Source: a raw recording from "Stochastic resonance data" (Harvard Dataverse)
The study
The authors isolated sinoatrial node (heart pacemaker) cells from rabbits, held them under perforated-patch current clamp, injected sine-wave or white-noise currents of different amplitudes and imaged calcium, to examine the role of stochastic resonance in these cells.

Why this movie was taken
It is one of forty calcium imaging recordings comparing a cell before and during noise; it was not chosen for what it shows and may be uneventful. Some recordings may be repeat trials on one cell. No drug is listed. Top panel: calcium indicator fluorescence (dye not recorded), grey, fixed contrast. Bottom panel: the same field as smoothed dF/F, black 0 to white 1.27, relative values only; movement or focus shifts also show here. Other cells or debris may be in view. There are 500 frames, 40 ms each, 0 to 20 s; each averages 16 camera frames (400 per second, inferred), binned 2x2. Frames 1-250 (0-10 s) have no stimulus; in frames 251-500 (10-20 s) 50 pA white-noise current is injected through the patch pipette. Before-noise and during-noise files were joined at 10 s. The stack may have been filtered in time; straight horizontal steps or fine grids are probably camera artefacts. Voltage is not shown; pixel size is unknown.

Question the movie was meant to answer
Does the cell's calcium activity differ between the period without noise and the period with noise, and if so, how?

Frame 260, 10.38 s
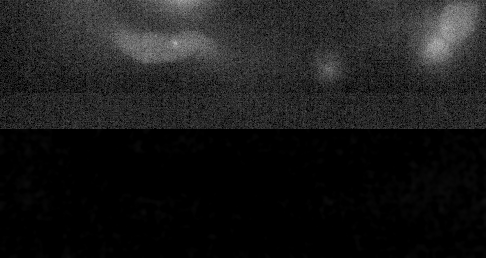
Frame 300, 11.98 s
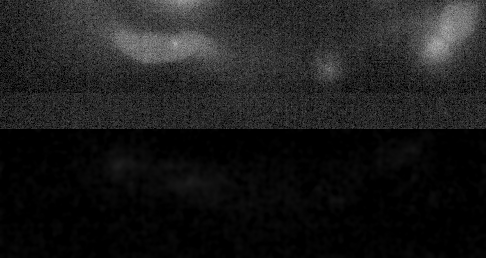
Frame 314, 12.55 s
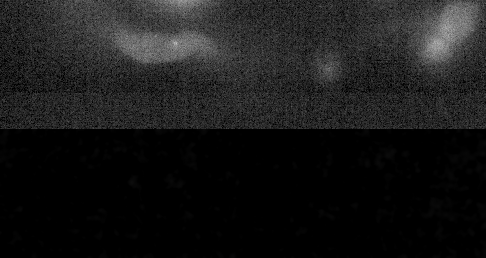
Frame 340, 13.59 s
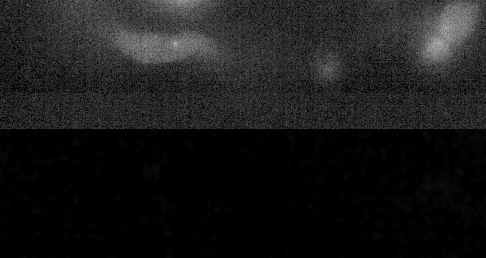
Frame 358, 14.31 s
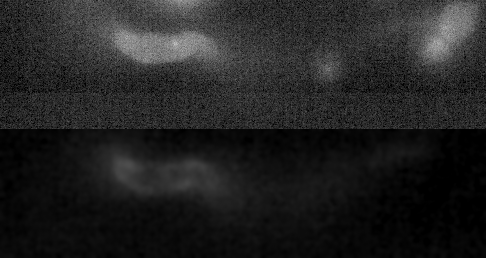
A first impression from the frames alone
Noise makes beat intervals far more variable while leaving mean rate almost unchanged. Seen and measured in the notes: intervals average 0.556 s (SD 0.025) without noise and 0.542 s (SD 0.089) with it; uneven gaps are visible in the kymograph. Inference: small injected current can advance or delay threshold, so 50 pA acts here as timing jitter on an already beating cell rather than a rescue or steady acceleration. This directly answers the movie's question, but it is one trial without voltage or a later noise-free period.

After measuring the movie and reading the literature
Heart pacemaker cell beats unevenly during injected noise
In one heart pacemaker cell recording, beat-to-beat timing became about three times more variable while a small random current was injected and the average rate showed no clear change; one other recording showed a smaller rise, two did not, and the source study already describes noise disturbing the rhythm of fast-beating cells.

The first reader's numbers hold. Before noise the cell in 613 beats every 0.555 s with an SD of 0.026 s, a CV of 4.6%, near the roughly 5% published for isolated rabbit pacemaker cells. With noise the mean is 0.541 s and the SD 0.088 s. Twelve of 18 intervals fall outside the baseline range. The SD ratio is 3.4 (95% 2.3-5.3; p 0.001), or 3.8 with trends removed, and the spread is raised in both halves of the noise period. Frame averaging adds about 6 ms, and the join between files shows no odd interval. "Mean rate almost unchanged" is less secure: a gain of about 10% fits the same data.

The test that would show cause, matching beats to the injected current, cannot be run here; nor is there a recovery period or repeat. The nearest substitute came out against a general rule. In 576, which kept beating after noise stopped, intervals during steady noise were no more variable than afterwards (SD 0.026 against 0.036; p 0.38). It was silent before noise, so it may not be a fair comparison, but it counts. In slow cell 604, 50 pA sped up beating without a significant change in spread. Only 615, regular at 2 Hz, became more variable (25 pA; p 0.02, and 0.003 detrended). Noise therefore goes with greater variability in 2 of 4 testable recordings, and whether these are separate cells is unknown.

For 613 I still think noise is the likely cause (0.8): the change begins with the noise, persists, and is far larger than the 1.5-fold difference between no-noise halves in the three faster recordings. Slow 604 shows a 3.6-fold difference between its short halves, which warns against reading much into few beats. The simplest mechanism is that the current brings threshold forward in some cycles and delays it in others. Intervals move both ways without serial correlation, as expected, but the mechanism is inferred. Calcium release could contribute.

Three small calcium rises that collapse before a later full beat appear in noise and none in baseline. They are real signals, but the difference is not significant, similar ones occur before noise in 604, and 615 has none.

The source paper, PMC13174630, measures firing CV with and without noise and reports that fast, rhythmic cells become dysrhythmic. Its moderate group, which would include this 1.8 Hz cell, showed no significant change except at 25 pA. What remains is one individual recording that departs from a group mean: a sound observation, and not a new phenomenon.

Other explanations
1) Spontaneous rhythm change coinciding with 10 s: about 0.15. Against: in three faster recordings (613, 615, 576) no-noise halves differ in SD by at most 1.5-fold. For: in slow 604 they differ 3.6-fold, though with only 3 and 4 intervals and one short interval; one trial. 2) Sampling, thresholding, join, drift or saturation: under 0.02 (sampling SD 0.006 s, four methods, detrending, normal seam interval, 0.6% saturated). 3) Noise acting partly through altered local calcium release: about 0.3 as a contributor; the small diastolic rises are compatible, and the paper reports larger local releases in dormant cells under noise; not separable without voltage. 4) Irregularity secondary to slowing: under 0.03; the mean did not lengthen. 5) A modest acceleration, as in the paper's group means, accompanies the jitter: not excluded by the confidence interval.

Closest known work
Nearest: PMC13174630 (opened, passages): same preparation, zero-mean white noise and CV measure, noise-induced dysrhythmia in fast cells. What is left here: one 1.8 Hz recording whose CV rises at 50 pA, against no significant group change for that rate class at most amplitudes; an individual departure from a mean. PMC3695077 (opened, passages): rabbit SAN cells, intrinsic CV about 5%, cycle variation linked to local calcium release timing; no injected noise. PMC4062511 (opened, passages): guinea pig SAN cells, electrical noise in diastolic depolarization and cycle variability under drugs; it cites Clay and DeHaan 1979, seen only as a reference. PMC3403383 (search abstract only, not opened): small noisy currents switch a squid axon pacemaker between firing and quiescence.

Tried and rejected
Rejected as causes: timing method, frame-rate jitter, file join, linear drift. The mixed mask in 615 was split: both areas give the same result. Noise-off test in 576: negative. Dependence of transient height on the preceding interval: not significant (r 0.30, p 0.33; r 0.33, p 0.62). Enrichment of small diastolic rises: not significant (which crashed after 613; rest redone). Could the data handling have produced it? Averaging 16 camera frames limits timing to about 6 ms SD; it cannot make an SD of 88 ms. Ten-second excerpts hold few beats and can misstate spread, as the uneven halves of 604 show. The whole-cell mean hides local release; the dF/F panel was not used for timing.

